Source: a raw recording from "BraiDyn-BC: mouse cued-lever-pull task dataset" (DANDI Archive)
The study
25 water-restricted, head-fixed mice learned over 15 sessions to pull a lever with the right forelimb after a tone for water, while the dorsal cortex was imaged. The same mice were also imaged at rest and, under anaesthesia, during sensory stimulation.

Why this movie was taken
It is one of many recordings in an open collection, not chosen for its content. Male mouse VG1-GC#85 (VGluT1-Cre::Ai162, 115 days old), awake and satiated, after training day 8; lever free, no tones or rewards. GCaMP6s in excitatory neurons, seen through the intact skull, reports population calcium, not single cells. Left panel: blue-excited fluorescence, fixed contrast. Right panel: blue minus violet dF/F (reduces blood-flow signals; some remain on vessels), against each pixel's 25th percentile in the clip, black -11.9% to white +42.8%. Olfactory bulbs top, visual cortex bottom, left hemisphere left. 199 frames, 0 to 59.4 s, about 0.3 s apart, each averaging 9 raw frames, so faster changes are blurred. Motion-corrected by the authors; no bleaching correction. No scale. No pulls or licks detected. Load-sensor body movement (2 s means, 1 = session average) is 0.3-0.6 except 2.9 at 36-38 s, 4.5 at 40-42 s, 3.0 at 44-46 s and 1.2 at 48-50 s.

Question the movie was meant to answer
How does activity across the dorsal cortex vary over time and place at rest, and does it relate to body movement?

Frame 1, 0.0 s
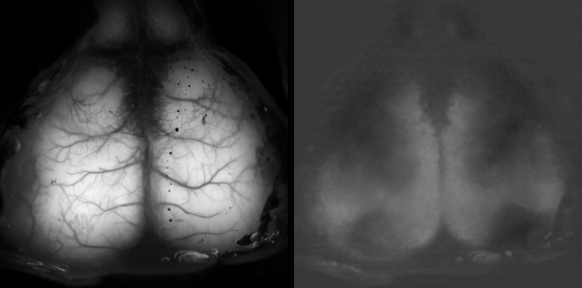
The dorsal cortex of an awake, satiated mouse is at rest here, with the lever free but no tones or rewards. Its excitatory neurons carry GCaMP6s, which brightens when spiking and synaptic input let calcium in. Each point sums many cells and their dendrites and axons, probably weighted toward the upper layers. From front to back, the olfactory bulbs give way to frontal motor cortex, then somatosensory cortex, with retrosplenial cortex along the posterior midline and visual cortex behind and to the side. Callosal fibres and shared thalamic and neuromodulatory input usually keep the two hemispheres in step. The recording asks how this activity wanders without a task, and whether it follows body movement.

At the start, the medial network is moderately active. Retrosplenial cortex and the medial frontal strip ahead of it sit roughly 10% above their own low reference, as do posterolateral bands bordering visual cortex. Lateral frontal and somatosensory cortex and part of visual cortex lie near that reference. The pattern is nearly mirror-symmetric, which fits bilateral coupling. With the load sensor low, it probably reflects internally generated activity in quiet wakefulness, although one frame cannot show whether it is rising or fading. The dark midline gap is probably the sagittal sinus, not silent cortex.

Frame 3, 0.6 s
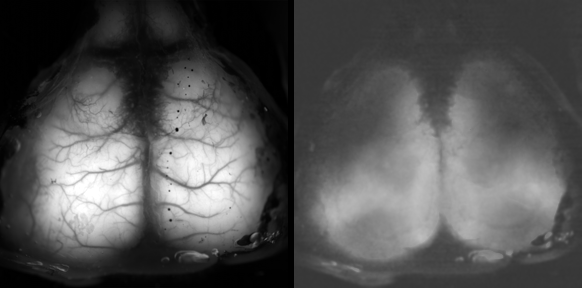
The dorsal cortex is in the rising phase of a spontaneous event, which settles the question left open at the start. Excitatory populations in retrosplenial cortex, the medial frontal strip and the band in front of and beside visual cortex roughly double their calcium signal in 0.6 s, to about 20% above reference. Most of that rise comes in the first 0.3 s. Visual cortex joins from near its reference but stays weaker than its surround, while lateral frontal and anterior somatosensory cortex change least.

Because medial and posterolateral regions climb together in both hemispheres, with no clear wave crossing between them at this frame rate, shared drive is likely: probably recurrent and callosal coupling on top of common thalamic input. Blood-flow changes usually develop more slowly, so they are unlikely to explain the bulk of this rise. The load sensor is low, which argues against gross body movement, but its 2 s means could hide a brief twitch or whisking.

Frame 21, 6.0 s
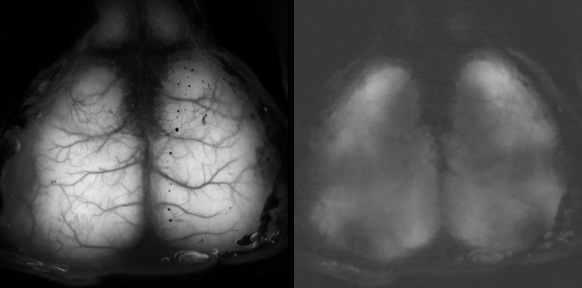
The posterior event peaks and ends, and the cortex then alternates between two network states. By 1.5 to 2.4 s, retrosplenial, posterior somatosensory and visual populations are strongly active, reaching about 35% in the band in front of and beside visual cortex; a small lateral focus in the right hemisphere passes the display ceiling, about 43%, at 1.8 s. Meanwhile anterolateral frontal cortex sinks below its reference. By 3.3 s the posterior signal has fallen by roughly half, with retrosplenial cortex dropping below the cortex beside it, and the frontal cortex has risen. The frontal populations dominate at 4.2 s, give way to a weaker posterior rebound at 5.1 s, and return at about 24% by 6.0 s, in both hemispheres.

This opposition argues against one global arousal signal. Mutual suppression through inhibitory neurons or alternating thalamic drive could produce it, but neither is measured here. GCaMP6s decays slowly, so the steep posterior fall suggests that spiking dropped abruptly. Residual blood signal could deepen the frontal dip. Load-sensor movement stays low and no licks were detected, although whisking or subtle facial movement could still contribute.

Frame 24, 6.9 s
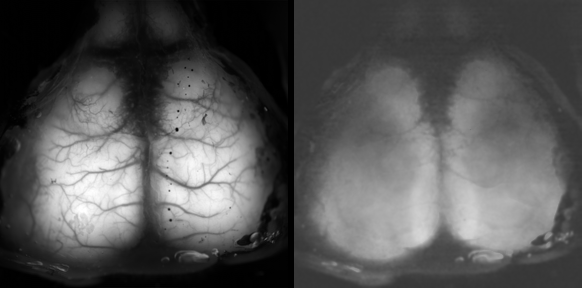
The cortex switches back to its posteromedial state, this time with retrosplenial cortex strongest. Most of the posterior rise comes by 6.3 s, when retrosplenial and visual populations in both hemispheres brighten together while the anterolateral frontal peak is already fading. By 6.9 s retrosplenial cortex reaches roughly 30% and visual cortex a little over 20%, and activity has spread forward into somatosensory cortex that lagged at first. Lateral frontal cortex has fallen from about 24% to about 10%, so it is still declining rather than silent.

Medial frontal cortex rises with the posterior regions as its lateral neighbour falls, so the opposition is better described as medial and posterior against anterolateral than as back against front. Retrosplenial and secondary motor areas are reciprocally connected in mice (PMC12014379), which probably helps recruit them together, perhaps with shared thalamic drive. The overlap with the frontal state, lasting through this whole rise, may partly reflect slow GCaMP6s decay in frontal cells. The load sensor remains low, so gross movement is an unlikely trigger.

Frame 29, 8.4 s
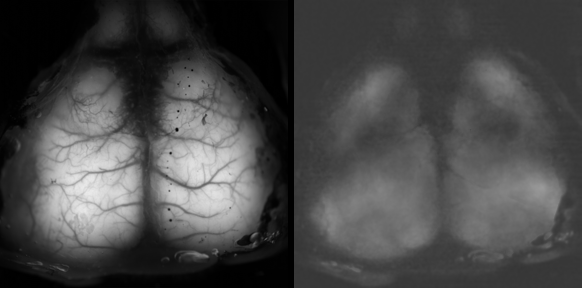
The posteromedial event breaks up into two pulses with different territories, then hands over to anterolateral frontal cortex. Retrosplenial and posterior populations stay near 25-30% at 7.2 s while lateral frontal cortex falls back to reference. The posterior signal then drops by 7.5 s, losing about two fifths in retrosplenial and visual cortex but less in parietal cortex, and rebounds by 7.8 s. This second pulse is strongest in a lateral band across posterior somatosensory and parietal cortex. Retrosplenial cortex recovers only partly, and visual cortex lags as a weaker patch in each hemisphere.

By 8.4 s the posterior and medial frontal populations have faded again and an anterolateral frontal strip reaches about 15%, so the opposition recurs. The cortex between stays near reference, so nothing here shows a wave rolling forward. Such matched bilateral reversals suggest that synchronous bouts of spiking and pauses, perhaps thalamocortical, recruit different area groups each time. Blood flow is too slow to explain the dip and rebound, though 0.3 s sampling may blur a faster rhythm. Load-sensor movement remains low.

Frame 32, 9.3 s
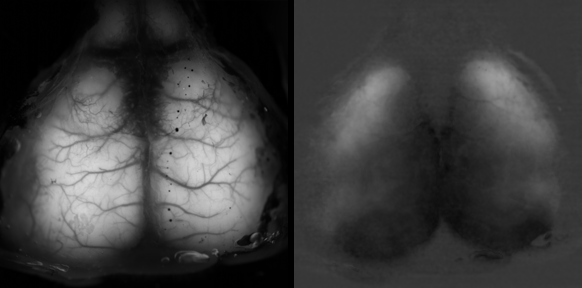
The cortex settles fully into its anterolateral frontal state, as posteromedial populations fall quiet. Retrosplenial and visual signals decline steadily from roughly 10% above reference to 5-7% below it, lowest along the midline and in visual cortex, while medial frontal cortex falls only to about its reference. A weak remnant in the lateral posterior band outlasts them. Meanwhile the frontal strip climbs to about 20% and extends backward along the lateral edge, probably into orofacial motor and somatosensory cortex, in both hemispheres.

The smooth decline over 0.9 s fits calcium clearing from GCaMP6s-expressing cells after spiking has largely stopped. Reduced recurrent and thalamic excitation could explain this without active suppression. Because the reference is a 25th percentile, falling below it means unusually low signal, not negative activity. Delayed, incompletely corrected blood flow from the earlier posterior event could deepen the trough, but would not readily explain the frontal rise. The load sensor stays low, although small facial movements could engage this lateral territory.

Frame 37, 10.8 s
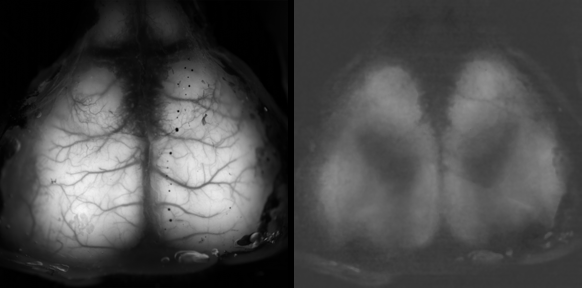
The cortex holds its anterolateral frontal state for about another second, then switches abruptly to a nearly cortex-wide activation. Until 10.2 s the frontal populations stay near 20% above reference while visual cortex sinks to about 10% below it. That deepening fits calcium still clearing after reduced spiking, perhaps exaggerated by delayed blood signal from the earlier posterior event. By 10.5 s the frontal signal has fallen by about a third.

Within the next 0.3 s, retrosplenial, medial frontal and lateral somatosensory cortex rise together in both hemispheres to 10-15%, as the frontal pole brightens slightly again. Visual cortex climbs just as steeply but from its trough, so it only regains its reference. A central patch in each hemisphere, probably limb and trunk somatosensory cortex, also stays close to reference. Frontal and posterior populations can therefore be active together, so their opposition is a recurring pattern, not a fixed rule. Such simultaneous recruitment suggests broad thalamic or neuromodulatory drive that largely spares body somatosensory areas. The low load sensor argues against gross movement, but whisking remains possible.

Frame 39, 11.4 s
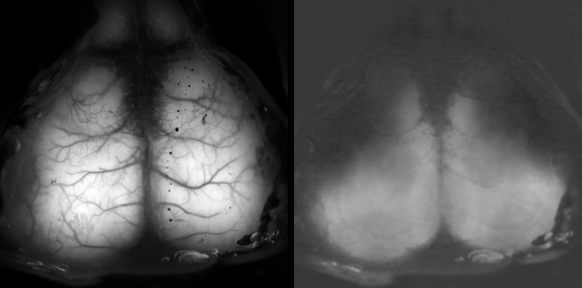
The cortex turns its brief, nearly cortex-wide activation into a strong posteromedial event, with frontal populations dropping out as posterior ones climb. Retrosplenial, posterior somatosensory and visual populations in both hemispheres rise to about 20-25% above reference by 11.4 s. Visual cortex gains most, catching up with its surround. The spared body somatosensory patch now joins, filling from its posterior and medial sides, while medial frontal cortex stays active.

Anterolateral frontal cortex fades by 11.1 s and is slightly below reference by 11.4 s, along with the anterior lateral somatosensory territory. Such a fast loss, despite slow GCaMP6s clearance, suggests that spiking there nearly stopped, perhaps through feedforward inhibition or withdrawn thalamic drive. The joint activation at 10.8 s therefore now looks more like a short overlap between states than sustained, uniform drive. The load sensor is low, so gross movement remains an unlikely trigger.

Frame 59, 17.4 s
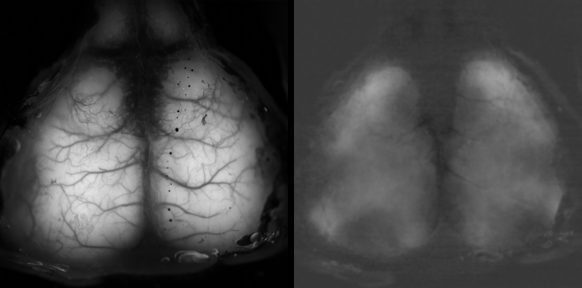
The posteromedial event builds to its strongest overall level so far, stays active in separate pulses for about five seconds, then hands over to anterolateral frontal cortex. By 12.3 s posterior somatosensory, parietal and visual populations reach roughly 33-38% above reference and retrosplenial cortex about 30%, while lateral frontal cortex stays near or slightly below its own.

At 13.5 s frontal cortex joins at about 15-20% as the posterior signal falls to about 25%. Only a small patch in each hemisphere, probably near forelimb sensorimotor cortex, lags. Coactivation therefore recurs, but here posterior activity outlasts it: lateral frontal cortex is back at reference by 14.7 s while posterior populations stay at 20-30%. Slow GCaMP6s decay alone cannot explain that persistence, because the posterior signal climbs again to about 30% at 15.0 and 16.5 s, so renewed spiking sustains it. A brief frontal bout at 16.2 s is cut short by the second of these pulses.

Between 16.5 and 17.4 s, retrosplenial cortex drops close to reference and frontal cortex rises past 20% in both hemispheres, leaving a lateral posterior remnant. Such a bilateral switch fits coordinated thalamocortical drive. The load sensor remains low.

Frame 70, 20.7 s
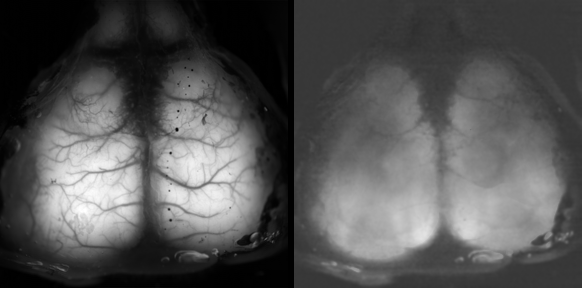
The cortex completes its handover to the anterolateral frontal state, holds it for about two seconds, then switches sharply into a posteromedial event. At 18.0-18.6 s the frontal populations stay near 25%, reaching back along the lateral edge, while retrosplenial and visual cortex fall to or slightly below reference.

The switch back has two steps. By 19.2-19.5 s retrosplenial, medial frontal and parietal populations recover to roughly 6-10% while frontal cortex is still active and visual cortex lags; this weak activation stalls as frontal cortex fades to about 18% by 20.1 s. Over the next 0.6 s, caudal retrosplenial cortex leads a surge in both hemispheres, passing 30%, while visual, parietal and lateral posterior populations follow to roughly 20-25%. Medial frontal cortex rises again, and the central body somatosensory patch lags retrosplenial cortex once more.

The stall suggests that partial recruitment does not by itself ignite the full event, which probably needs stronger recurrent or thalamic drive. Frontal activity was already fading before the surge, so strong posterior firing is unlikely to have started that decline. The load sensor remains low.

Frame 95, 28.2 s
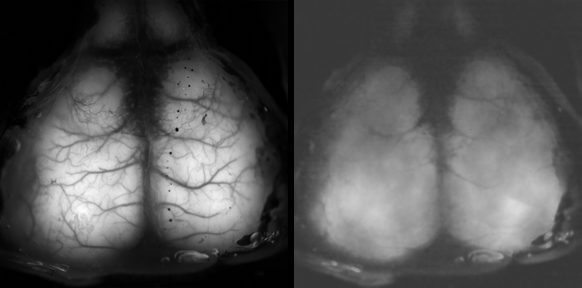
The posteromedial event becomes the strongest so far, then persists in shifting forms through 28.2 s without a full handover to frontal cortex. By 23.1 s visual, parietal and caudal retrosplenial populations are near 40% above reference, and at 23.4 s parts of them pass the display ceiling, so the true peak is hidden. The lagging body somatosensory patch has joined, while anterolateral frontal cortex sinks a few percent below reference in both hemispheres.

Between 24.0 and 25.2 s the posterior signal falls to about 25-30% as lateral somatosensory cortex joins and frontal cortex recovers to 10-18%, another coactivation. A third configuration follows at 27.0 s: a parietal-posterior somatosensory band stands out as visual cortex weakens and frontal cortex fades again. By 28.2 s the focus lies near the front border of visual cortex, retrosplenial cortex is weaker than before, and frontal cortex is recovering.

Visual cortex brightens anew after dimming, so renewed spiking rather than slow GCaMP6s decay probably sustains this phase, perhaps through shifting thalamocortical recruitment. The olfactory bulbs also rise slightly, possibly with sniffing or blood flow. The load sensor remains low, so even the strongest event needs no gross movement.

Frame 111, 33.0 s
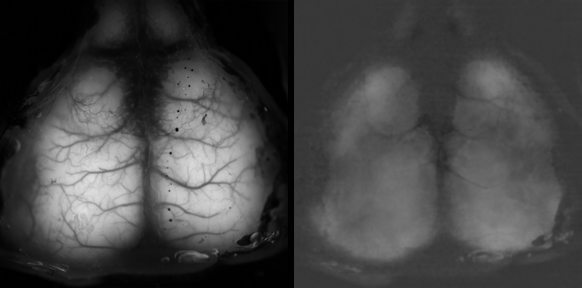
The long posteromedial event winds down while anterolateral frontal cortex fires in repeated bouts, rather than taking over in one clean switch. Frontal populations in both hemispheres peak at about 25% above reference at 28.8-29.1 s as posterior cortex falls to about 20%. Visual cortex then brightens again at 29.7 s as frontal cortex dims, so the opposition briefly returns.

A weaker frontal bout at 30.6 s coincides with further posterior decline. By 32.1 s lateral frontal cortex is close to reference, visual cortex has sunk to about 10%, and a parietal-somatosensory band outlasts both. A patch probably near forelimb sensorimotor cortex is again among the least active. By 32.7-33.0 s frontal cortex rebounds to about 15%, while visual cortex holds and the somatosensory band fades.

The frontal dip before this rebound implies separate spiking bouts, not one slowly decaying GCaMP6s signal. Waning recurrent or thalamic support could explain the stepwise posterior loss. The load sensor remains low, so gross movement is unlikely to pace these bouts.

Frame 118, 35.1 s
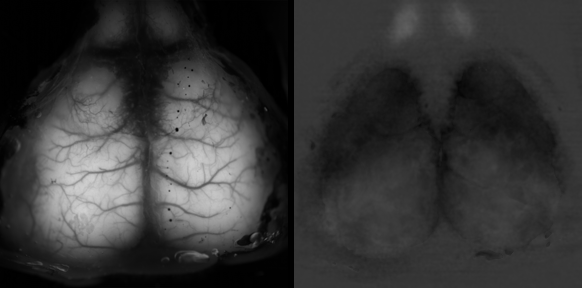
The cortex leaves the alternating pattern and falls quiet almost everywhere, while the olfactory bulbs become active. Frontal and posterior populations first fade together until 33.6 s. Visual cortex recovers to about 16% at 33.9 s, and wider posterior cortex to roughly 7-10% by 34.5 s, as frontal activity keeps dwindling, a last weak posteromedial bout. Between 34.8 and 35.1 s the signal drops abruptly in both hemispheres: frontal and anterior lateral cortex reach about 6% below reference, and posterior cortex sinks to about its reference.

The bulbs rise over the same last half second to roughly 5-7%, more clearly than earlier. Mitral and tufted cells express VGluT1, so sniffing could drive this. Together with the cortical drop, it may mark an arousal shift that withdraws synchronous thalamocortical drive, although neither breathing nor pupil is measured. In other mice the large fluctuations of anterolateral frontal cortex also start to shrink more than 2 s before running (PMC10592480). Blood-volume changes could deepen the frontal trough, but the opposite bulb response argues against uniform dimming. The load sensor is still low; clear body movement registers only in the 36-38 s bin, so this change precedes it.

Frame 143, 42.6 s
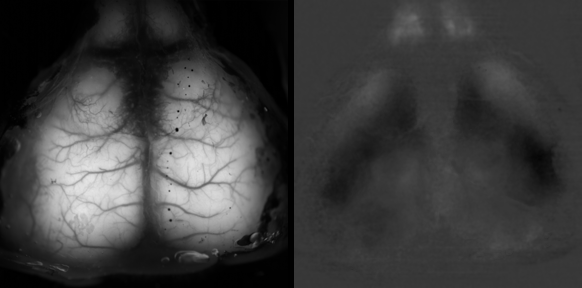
The cortex stays out of its large alternating events and becomes regionally divided as the mouse moves, which supports the arousal shift suggested earlier. The drop first deepens at 35.4 s, to 4-11% below reference across the cortex. In the 36-38 s movement bin, visual cortex briefly reaches 10-14% while the body somatosensory patches manage only about 4%, and medial frontal and lateral somatosensory cortex, probably whisker or mouth areas, sit below reference.

Between movement bins, at 39.0 s, frontal and lateral populations in both hemispheres fall to the display floor, roughly 12% below reference, while visual cortex stays slightly above. Reduced spiking could explain this, but the uncorrected fluorescence falls only about half as far, so part of the depth comes from the blood-flow subtraction.

The frontal trough is mostly gone by 40.2 s. In the 40-42 s movement bin a discrete patch in each hemisphere, probably limb and trunk somatosensory cortex, peaks near 12% at 41.1 s, fitting touch and proprioceptive feedback; running activates paw areas in other mice (PMC10592480). It fades by 42.0 s as a second frontal and lateral trough forms, and anterolateral frontal cortex recovers modestly at 42.6 s. The bulbs stay active throughout, with small bright foci late on, possibly glomerular input during sniffing.

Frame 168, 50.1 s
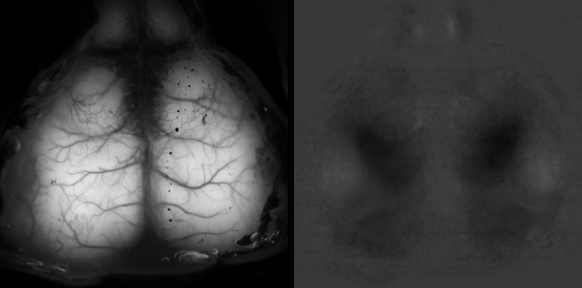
The cortex keeps its fragmented, movement-linked pattern, and the somatosensory areas behave differently in and out of movement. In the low-movement bin at 43.8 s, central body somatosensory and visual cortex sink to roughly 7% below reference, while a lateral patch in each hemisphere, probably whisker cortex, rises slightly above it. In the 44-46 s movement bin this reverses: the body patches reach about 10% at 45.0-45.3 s and the lateral patches dip. This repeats the 41.1 s response and strengthens the case for limb and trunk feedback or motor-related input.

By 45.9-47.7 s most of the cortex is near or below reference. The lateral patches rise again at 48.0 s, to about 10%, and anterolateral frontal cortex then fires a bilateral bout near 15% at 48.9 s, with only mild movement and little posterior opposition. By 50.1 s it has ended, the body patches are low again and the lateral patches slightly raised, perhaps with whisking. The frontal troughs at 43.2 and 46.8 s almost vanish in the uncorrected fluorescence, so blood-flow subtraction may account for much of their depth. The bulbs fluctuate and fade almost to reference, possibly as sniffing subsides.

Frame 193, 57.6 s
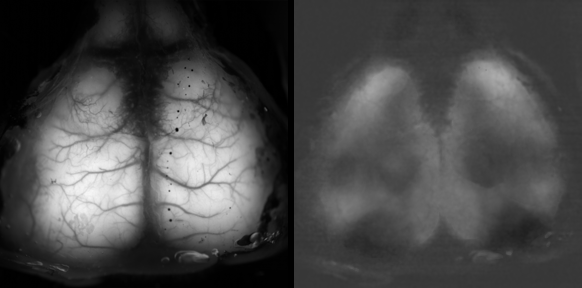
As the mouse goes still again, the cortex moves from its fragmented, movement-linked pattern back toward large bilateral network events. First the lateral patches, probably whisker cortex, pulse together with a medial frontal patch in each hemisphere, at 50.7 and 51.6 s, while visual cortex sinks to about 10% below reference. Whisker sensory and motor cortex are directly coupled, so this pairing would fit whisking, which the load sensor may miss. By 52.5 s retrosplenial cortex joins a third such pulse at roughly 8%, with the body somatosensory patch spared as at 10.8 s.

Anterolateral frontal cortex then fires in separate bouts: near 15% at 54.0 s, silent at 55.2 s and strong again by 56.4 s. By 57.6 s it passes 20% while retrosplenial and parietal populations reach about 10%, another coactivation.

Visual cortex is the exception: it reaches the display floor at 54.6-55.2 s, returns to reference by 55.8 s, dips again at 56.7 s and is near or just below reference at 57.6 s. Its low spiking, probably exaggerated by blood-flow subtraction, suggests posterior recruitment is still incomplete. The low load sensor fits falling arousal and returning synchronous thalamocortical drive, though arousal itself is unmeasured.

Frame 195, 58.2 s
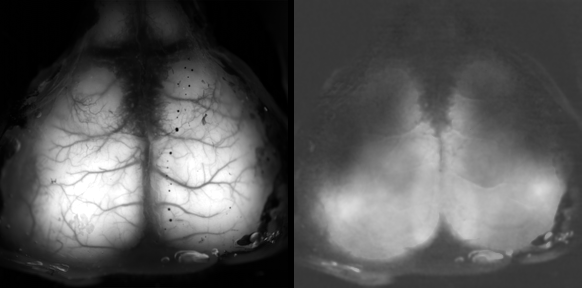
The cortex completes its return to the large alternating events: posteromedial populations ignite in both hemispheres as the anterolateral frontal bout ends. Retrosplenial cortex starts slightly first, at about 18% by 57.9 s and 27-30% by 58.2 s. Visual cortex, the missing part before, climbs from just below reference to about 8% and then about 20%. A focus in the lateral posterior band keeps pace with retrosplenial cortex and exceeds 30% by 58.2 s. The body somatosensory patch lags again, clearly only in the right hemisphere.

Frontal cortex fades from about 20% to near reference over the same 0.6 s, while its medial strip rises with the posterior network. This speed points to renewed posterior spiking, since slow blood-flow recovery could not erase the visual trough so quickly. The earlier weak coactivation probably was partial recruitment, now amplified by recurrent or thalamic drive. With little gross movement, this supports a return to the earlier resting pattern.

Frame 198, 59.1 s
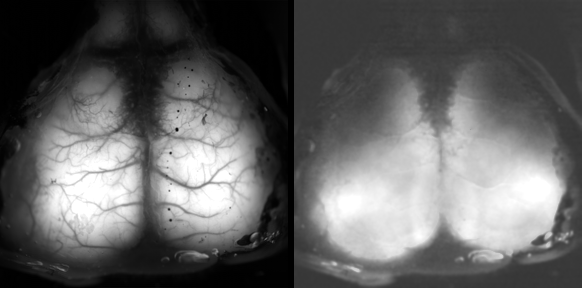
The posteromedial event grows to rival the strongest earlier one, about ten seconds after the last mild movement. The focus in the lateral posterior band becomes its strongest point: by 58.8 s it passes the top of the display range, above about 43%, in both hemispheres, more widely in the right, so its true peak is hidden. It is the strongest point but not the first, because retrosplenial cortex began to rise slightly earlier. The same right-hemisphere site was the brightest at 1.8 s. Visual and retrosplenial populations reach roughly 33-39% and level off in the last 0.3 s. The body somatosensory patch fills to just over 30%, and the active border creeps forward, while lateral frontal cortex stays near reference.

Strong local recurrent excitation at this site, on top of shared bilateral drive, could explain its height, although slow GCaMP6s summation can also make steady firing look like a continuing build-up. Load-sensor movement is low again. In this clip, then, large alternating events accompany stillness and fragmented patterns surround movement, which is consistent with arousal-dependent switching but, from one movement episode, does not prove it.

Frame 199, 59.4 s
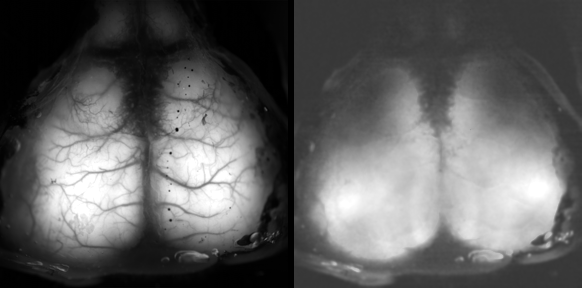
The posteromedial event stops growing and begins to ebb as the clip ends. Visual and retrosplenial populations in both hemispheres lose a few percent, to roughly 30-36% above reference, with the dimming clearest in posterolateral visual cortex. The lateral posterior focus contracts but still saturates the display, mainly in the right hemisphere. The body somatosensory patch holds near 30%, so its contrast with surrounding cortex weakens, and medial frontal and lateral somatosensory cortex, the last to join, edge up to about 25-30%.

The early-joining retrosplenial cortex thus fades while late ones persist, as expected if recruitment spread outward and recurrent or thalamic drive is now waning. Because GCaMP6s clears slowly, so small a loss in 0.3 s means spiking has probably eased, not necessarily stopped. Anterolateral frontal cortex stays near reference, so the posterior decline starts without a frontal takeover. One interval cannot separate a true ending from a dip between pulses, like the one at 7.5 s. Load-sensor movement is low.

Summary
Excitatory populations across the dorsal cortex fire together through recurrent, callosal and thalamic connections, and their calcium shows which areas are jointly active. From 0 to about 33 s, the still mouse's cortex alternates between two bilateral states. In one, retrosplenial, medial frontal, parietal and visual populations rise together, passing the display ceiling (about 43%) at 23.4 s. In the other, anterolateral frontal cortex reaches about 20-25% while posterior areas fade, as at 9.3 s. The two are opposed on average (correlation about -0.65), but not strictly: both are active together at 13.5, 25.2 and 29.1 s.

At 34.8-35.4 s the cortex dims almost everywhere while the olfactory bulbs brighten. Around the movement bins (36-50 s) activity is weaker and fragmented, with patches in probable limb and trunk somatosensory cortex peaking at 41.1 and 45.3 s. Frontal bouts return from 48.9 s, probable whisker and medial frontal areas pulse together at 50.7-52.5 s, and by 58.2-59.1 s a large posteromedial event ignites, starting to ebb at 59.4 s. Changing thalamocortical drive and arousal probably shape these shifts, but neither was measured.

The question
The movie answers the first part clearly: resting activity varies over fractions of a second to several seconds, mainly as matched bilateral patterns that set posteromedial against anterolateral frontal cortex (9.3, 23.1 and 59.4 s).

It answers the movement part only partly. Large events occur while the load sensor is low, so they need no gross movement. The bulb signal follows the 2 s movement means (correlation about 0.74). The body somatosensory patches are raised in two of the three main movement bins, weakly in the first, and low at 43.8 and 50.1 s. In another resting clip from this mouse, much stronger movement raised the bulbs, body patches and visual cortex and lowered part of frontal cortex, which supports a real link. However, this clip has one movement episode, the change at 35 s precedes the first movement bin, and the troughs from 39 s on are shallower without the blood-flow subtraction. Causality is unresolved.

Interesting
First, the strong alternation may mark low arousal or drowsiness rather than ordinary quiet wakefulness. Three other awake clips of this mouse lack it (correlations -0.04 to 0.19). In other mice, anterolateral frontal cortex decouples from posterior areas in prolonged, low-arousal rest (PMC10592480), and head-fixed mice often fall asleep with open eyes (PMC7758068). Confidence is moderate for low arousal and low for sleep; EEG, muscle tone and pupil would test it.

Second, the cortex falls quiet as the bulbs brighten at about 35 s, before the 36-38 s movement bin. This could mark arousal and sniffing that precede movement. I am moderately sure of the order but unsure of the cause; breathing and face video over many movement onsets would test it.

Third, retrosplenial cortex rises first among the posterior areas in the events near 6, 11, 20 and 58 s, by roughly 0.1-0.3 s, whereas the lateral posterior focus that saturates at 1.8 and 58.8 s is the strongest point but not the first. Body somatosensory cortex lags retrosplenial cortex. Confidence is low to moderate, because these leads are at or below the frame interval; onset maps from the raw frames over many events would test them, and local silencing whether retrosplenial cortex is needed.

